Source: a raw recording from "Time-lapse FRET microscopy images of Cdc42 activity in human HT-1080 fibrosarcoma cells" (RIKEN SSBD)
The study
Human HT-1080 fibrosarcoma cells were transfected with a FRET biosensor, Raichu-Cdc42 (11 recordings) or Raichu-Rac1 (8 recordings), replated on collagen-coated glass for about 1 hour and filmed during spontaneous random migration in 10% serum.

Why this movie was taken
It is one of the Rac1 recordings, collected to relate local GTPase activity to edge movement; it was not chosen for what it shows. No drug or stimulus is recorded. Widefield, 60x oil. Two panels show the same field at the same time, each 111 µm wide (0.329 µm per pixel). Left, grey: CFP + FRET emission, the amount of membrane-targeted sensor, not activity. Right: FRET/CFP ratio, reporting Rac1 activity, blue (1.66) to red (2.52); brightness follows sensor intensity and very dim areas are black. There are 121 frames; the interval is uncertain (archive 10 min, about 1 min more likely), so rely on frame numbers. Channels were background-subtracted and smoothed. Bleaching is uncorrected, so slow whole-cell colour drift may be technical; fine speckle is noise, and ratios at dim edges or on debris are unreliable.

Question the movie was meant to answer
How, if at all, does local Rac1 activity relate to protrusion and retraction of the cell edge?

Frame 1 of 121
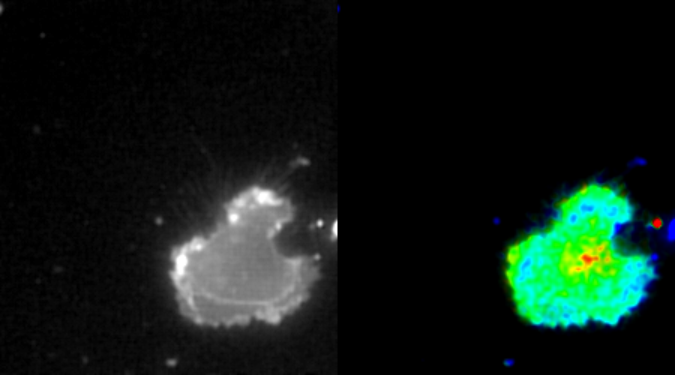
This HT-1080 cell crawls by pushing its edge out with branched actin, anchoring it to collagen through integrins and pulling in other regions by actomyosin contraction. In other cells, GEFs load Rac1 with GTP at the membrane, and active Rac1 recruits the WAVE complex, which drives Arp2/3 to build lamellipodia and ruffles; GAPs switch it off. In the Raichu sensor, GTP-bound Rac1 folds onto its binding domain and raises FRET, so the ratio reports the local GEF–GAP balance. The movie asks whether that balance tracks edge advance and withdrawal without an imposed cue.

The cell is already spread, with several margins competing and no single clear front. Dense sensor along the left margin and the upper lobe probably marks ruffled, folded membrane, which stacks more sensor without implying more activity. Between these lobes the edge is concave and trails fine radiating fibres, most simply retraction fibres left as the cell withdrew, though filopodia are possible in a still.

The Rac1 ratio is highest near the cell centre, beside the notch, and lower just behind the ruffles. It is modestly raised along the left rim, but the two channels are offset by roughly 0.1 µm, which lifts left and upper rims and lowers right and lower ones, enough to explain this one. The central peak might reflect internal membranes; cell thickness alone is less likely, because sensor is no denser there. One frame cannot show which edges are moving.

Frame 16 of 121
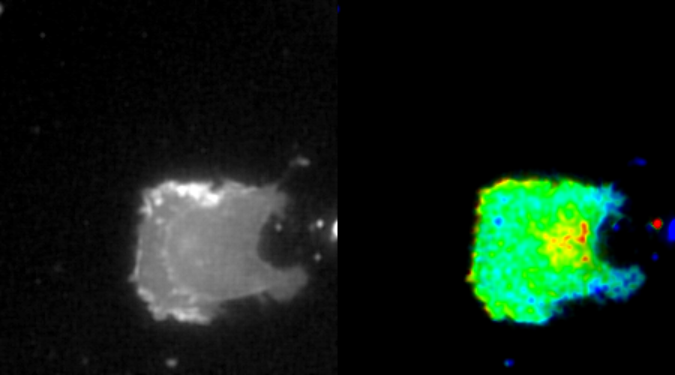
The cell gathers its competing margins into one broad front, and a Rac1 rim rises and falls with that front's advance. The left margin moves out about 12 µm by frame 14, then stops. The upper lobe spreads until about frame 6, then loses its ruffles. New ruffled membrane fills the neighbouring concavity, covering the ground where the fibres lay, and the upper side is still advancing when the left side stalls. Behind it, the lower rear margin withdraws into a narrow arm beside the widening notch, probably through actomyosin contraction and adhesion release.

The thin high-ratio rim on the left strengthens while that edge advances, peaks around frame 13 and weakens by frame 15 as it halts; it also extends along the newly filled side, while the trailing arms stay low. This fits local GEF activation feeding WAVE–Arp2/3. Channel offset probably supplies most of the rim's excess on this side, but a fixed offset would not make it rise and fade with movement. The larger central peak now borders the concave rear, where nothing protrudes, so a high Rac1 ratio alone does not predict protrusion.

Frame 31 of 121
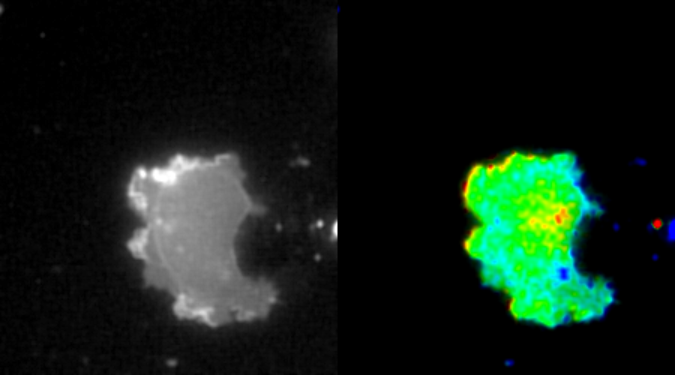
The single front does not last: the cell breaks it into several short-lived protrusions. The left margin, already stalled, loses the rest of its Rac1 rim by frame 21 as it begins to withdraw, while the upper margin pushes out a ruffled lobe with a raised rim. By frame 26 Rac1 activity strengthens along the upper-left shoulder, and by frame 29 a densely ruffled lobe projects there. At frame 31 two high-Rac1 lobes flank an indented margin with lower Rac1. This fits local bursts of Rac1 driving WAVE–Arp2/3, although only Rac1 is reported here.

The low-activity rear arm thins until about frame 23, then expands as a rounded lobe and merges with the lower margin. Its ratio rises together with the extension, at frames 24–25, and only to about the level of the cell interior, so extension here does not need a strong rim; Cdc42 or pressure-driven flow might contribute. The ratio then drops again as the lobe's tip starts to pull in at frames 30–31. The central peak persists through these switches, suggesting a cell-body pool rather than an edge signal.

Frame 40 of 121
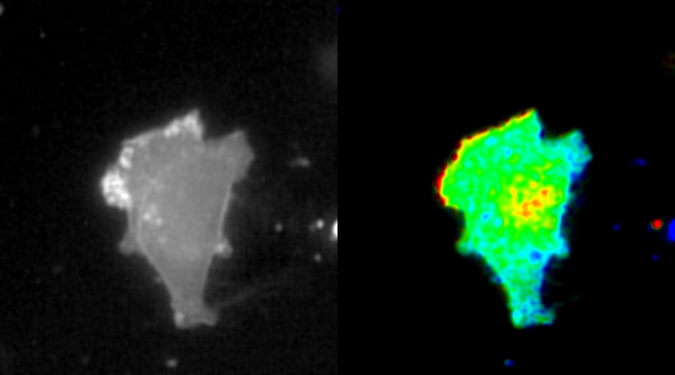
The cell repolarises toward the upper left: it merges the upper shoulder into one broad lamellipodium and dismantles competing protrusions. The front gains roughly 15 µm upward and 9 µm leftward, and its Rac1 rim grows from patches into a near-continuous band by frames 35–37, strongest at the densely ruffled flank by frame 40. The mid-left and lower lobes lose their Rac1 tips by about frame 37 as they shrink. A second upper prong extends with a weak rim, then stalls with low Rac1 by frames 39–40. Competition for limited GEFs or membrane tension might explain this winner-take-most outcome.

The rear lobe that had just spread collapses within about two to four frames, leaving retraction fibres. The notch straightens into a low-Rac1 side, and the lower body tapers into a tail whose tip stays anchored, probably under actomyosin tension.

High rims face left and low rims right, so slight channel misalignment could exaggerate polarity; however, the rim's loss from the mid-left edge suggests real local regulation.

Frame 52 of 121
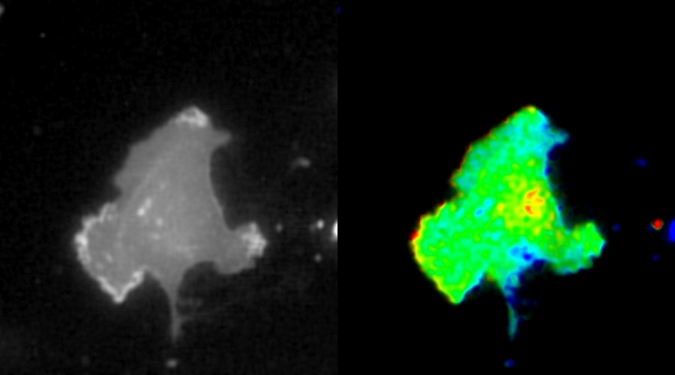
The cell abandons its upper-left front and reorganises into two opposed lamellipodia, so the "winner-take-most" polarity was only a passing state. The old front slows from about frame 37, stalls by frame 42 and partly withdraws over frames 43–46; its ruffles and strong Rac1 rim fade during the stall and withdrawal, not before the edge slows. Just below it, the shrunken mid-left projection starts moving out at frame 41, then fans into a ruffled lobe that reaches about 15 µm outward by frame 52. Its Rac1 rim builds alongside this movement, from low at frame 40 to its strongest around frames 48–51, when the fastest advance is already over. Here Rac1 activation accompanies and outlasts the expansion rather than preceding it, as if it reinforced a protrusion already under way.

From about frame 44 the opposite side extends a ruffled lobe roughly 10 µm; its edge ratio rises only to about the level of the cell interior, without a strong rim. Channel offset lowers rims on this side and raises those on the left, so the contrast between the two lobes is partly technical, as probably is the thin rim persisting on the stalled upper-left margin.

The tail tip briefly ruffles and lengthens with modestly raised Rac1, then thins after frame 48 to a low-Rac1 strand, probably because contraction and the diverging lobes draw its membrane and cytoplasm back into the body.

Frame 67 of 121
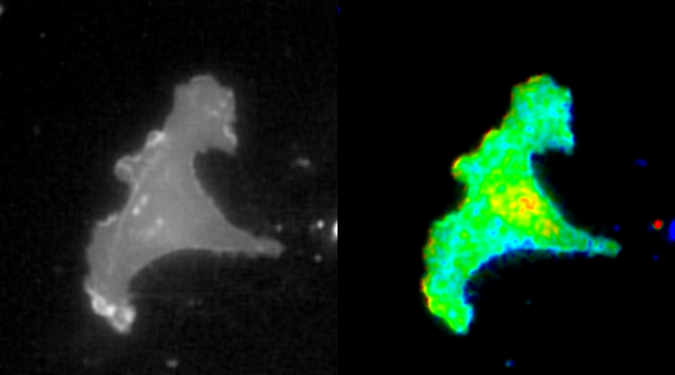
The cell replaces its two opposed lamellipodia with three narrow arms, and the ground between them is lost as the concave sides draw inward, probably under actomyosin tension. The left lobe stops advancing by frame 53, loses its ruffles and much of its Rac1 rim by frames 55–59, then narrows and withdraws. Its lower end re-ruffles and pushes down by frame 67, about 10 µm beyond the old lobe, with raised Rac1 on its outer side.

The opposite lobe keeps spreading to about frame 57 with its edge near the ratio of the cell interior, so it advances without a strong rim. Its ratio then falls as it collapses into a low-Rac1 arm by frame 65, while its tip gives up only about 3 µm, so it is probably still adherent. The tail is gone by about frame 62.

The upper lobe advances roughly 12 µm by frame 65 with a modestly raised rim at its tip, though its interior stays low, then slips back slightly. Its right-facing flank also spreads with a low rim, as expected if channel offset masks a rim there. Small ruffles or blebs with raised rims appear on the withdrawing upper-left side, so rims do not guarantee net advance.

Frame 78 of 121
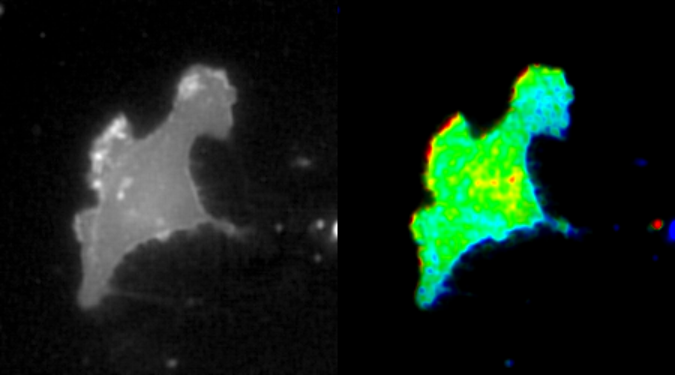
The cell shifts protrusive activity from its lower arm to the upper-left side. The small, Rac1-rimmed protrusion there grows into a lobe from frame 71 and, by frame 78, into a densely ruffled lamellipodium, about 8 µm farther left and 14 µm farther up, with one of the stronger rims so far. A small rimmed ruffle on a withdrawing side can thus become the seed of a new front, probably through WAVE–Arp2/3 activity.

The lower arm fans outward until about frame 72. Its tip rim weakens over frames 73–74, just as spreading stops and the arm begins to shrink, and the arm collapses to a low-Rac1 taper by frame 78. Rac1 loss therefore coincides with the switch to retraction rather than clearly preceding it. In other fibroblasts, edge Rac1 stays on while a protrusion stalls and switches off as it retracts (PMC4766498). Rim loss on an edge facing the same way argues against channel offset as the whole explanation.

The opposite arm thins to a neck behind a knob that holds until about frame 74, then withdraws quickly after frame 76, suggesting adhesion release under tension. The central Rac1 peak persists throughout.

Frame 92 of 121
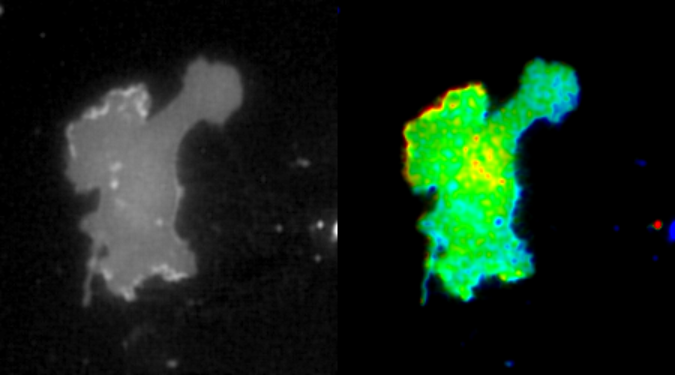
The cell rebuilds protrusions at both ends, now with unequal Rac1 signals. The upper-left front loses most of its ruffles and strong rim and withdraws slightly by frame 83. It moves out again from frames 84–85 as it re-ruffles, with the rim only partly recovered; advance is fastest around frame 88 and the rim strongest at frames 90–92, when the edge stands about 8–9 µm beyond its frame-78 position both upward and leftward. This pulsing supports edge Rac1 rising and falling with protrusion, here reaching its peak just after the fastest movement.

The concave, low-Rac1 lower margin buds at frame 80, sends out two ruffled lobes by frames 83–87, then fills between them, gaining roughly 15 µm. Its ratio rises as it extends but only to intermediate levels, with a patchy tip rim, so modest activation may suffice; channel offset lowers rims facing this way.

The old lower arm thins to a strand whose tip slips back only a few micrometres, probably still anchored and under tension; the opposite arm is reabsorbed. The upper lobe loses its ruffles and its rim by frame 90 and becomes a low-Rac1 knob. It does not collapse, but its tip draws back about 4 µm by frame 92, so low Rac1 here goes with slow retraction.

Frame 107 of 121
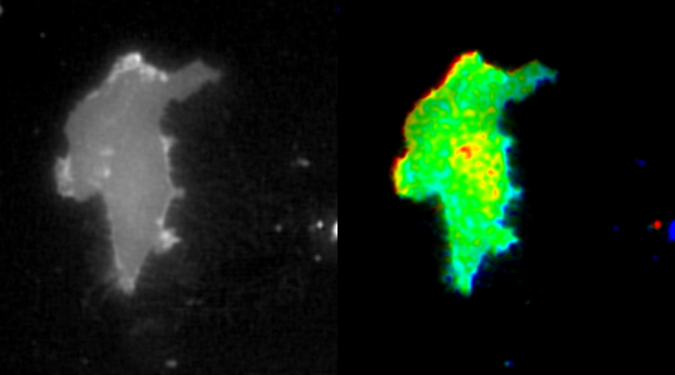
The cell consolidates its upper-left front and gives up its other ends, becoming a broad head with a tapered tail. The front spreads mostly by frame 97, then slows and loses its dense ruffles by frames 99–102. It re-ruffles at its crest and lower-left corner by frame 107, about 10 µm higher than at frame 92. Its Rac1 rim becomes patchier around frame 102 and strengthens again at these renewed protrusions, but also along the shoulder between them, which has barely moved since frame 97. A raised rim therefore does not guarantee advance, although channel offset probably supplies about half of the excess on this side.

The lower end extends a ruffled side lobe with raised Rac1 at its tip at frames 95–97. The lobe is largest at frames 98–99; its ratio then falls as it shrinks through frames 100–102, and it has collapsed by frame 103–104, leaving probable retraction fibres. Rac1 loss accompanies this retraction rather than clearly preceding it, as contraction probably overcomes adhesion. The low-Rac1 upper knob shrinks slowly to a short arm. New small ruffles on the opposite flank reach only low to intermediate ratios.

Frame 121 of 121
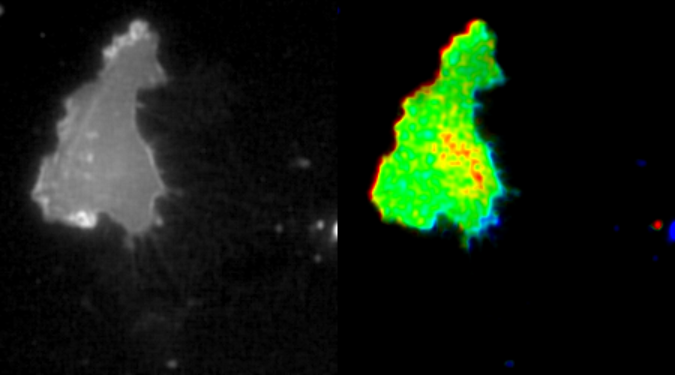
The cell ends by pulling in its tail and pushing its front forward as two Rac1-rimmed lobes. The lower-left lobe advances leftward mostly between frames 109 and 114. Its rim is already raised at frames 107–108, grows through the advance, peaks around frame 115 just as the edge stops, and is weaker but still present by frame 119. The crest gains about 10 µm as a narrow lobe with a raised tip rim. The shoulder between them moves only a few micrometres while the lobes outgrow it, so it becomes a concavity, yet it keeps a rim; high edge Rac1 again fails to guarantee advance.

The lower-left lobe also extends about 10 µm downward, with dense ruffles but little rim Rac1, even allowing for channel offset. The low-Rac1 tail shortens by about 16 µm in two main steps, at frames 107–110 and 114–117, leaving fibres, probably as adhesions release under tension. The old upper arm thins to a strand, then disappears.

Overall, Rac1 rims strengthen and fade with protrusion, but neither strictly predict nor always accompany it. Channel offset explains much of the left-and-upward rim bias, but not the link to movement, because in edges facing any given direction the advancing parts have the higher ratio. The central peak lies beside the non-protruding flank, still best explained as a cell-body signal.

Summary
This HT-1080 cell migrates by making and dismantling competing protrusions. In other cells, Rac1-GTP drives lamellipodia through WAVE–Arp2/3, while myosin contraction and adhesion release retract the rest; this movie reports only Rac1 and cell shape. The spread cell formed a left- and upward-facing front by frame 16, split it into several lobes by 31, and rebuilt it toward the upper left by 40. By frame 52 it had opposed lamellipodia, and by 67 three arms. An upper-left protrusion became a front by 78, weakened by 83, then recovered and spread through 92. A broad head and tapered tail followed by 107. By 121 the tail had shortened, leaving fibres, while two lobes led. The cell body moved roughly 60 µm up and left despite these switches. Rac1 rims grew and faded with protrusions, while a separate central peak travelled with the body. Bleaching makes whole-cell ratio drift uninterpretable.

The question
The movie answers this partly. Edge Rac1 is higher where the edge advances and lower where it retracts (correlation about 0.45 here; 0.5–0.6 in three other Rac1 cells of the set). Left and upper rims are exaggerated by a channel offset of about 0.14 µm, but the relation holds among edges facing each direction, and the other cells lack this bias. On average the rim ratio follows edge speed by one to a few frames in all four cells: the mid-left lobe was moving at frame 41 and its rim peaked at 48–51; the upper-left front slowed from 37 and lost its rim by 45. Rac1 fell as the lower arm (73–78) and side lobe (100–103) shrank, not clearly before. This suggests that Rac1 sustains protrusions more than it starts them, although thin new edges might read low at first, and at frames 107–108 a rim preceded leftward advance. Other work finds little delay (PMC10724141), or Rac1 elevation before protrusion (PMC8942371). The relation is not strict: lobes extended with modest ratios (23–31, 80–92), and the nearly stationary shoulder kept a rim (97–121). Correlation cannot show cause.

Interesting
1. A central high-Rac1 region follows the cell body, often beside the concave, non-protruding flank (frames 1, 31, 67, 121). Sensor is not notably denser there, so thickness alone is a weaker explanation than an internal-membrane pool. I am confident it persists, but not of its cause. Test with confocal FRET, nuclear and Golgi markers, and a non-binding sensor mutant.

2. Dense ruffles can lack high Rac1, as on the underside of the lower-left lobe at frames 107–121, even allowing for the channel offset. Folded membrane may outlast Rac1 activation, or another GTPase may sustain it. The mismatch is fairly secure; the mechanism is speculative. Test with bead-based channel registration, then image actin and Rac1 or Cdc42 sensors, with acute Rac1 inhibition.

3. Low-Rac1 ends retract at different rates: the lower arm collapses within a few frames (74–78), while the upper knob shrinks slowly (88–107). Adhesion strength might set the rate. Confidence is low, with so few events. Test by imaging paxillin with Rac1, and by switching Rac1 off locally with optogenetics, with and without myosin inhibition.

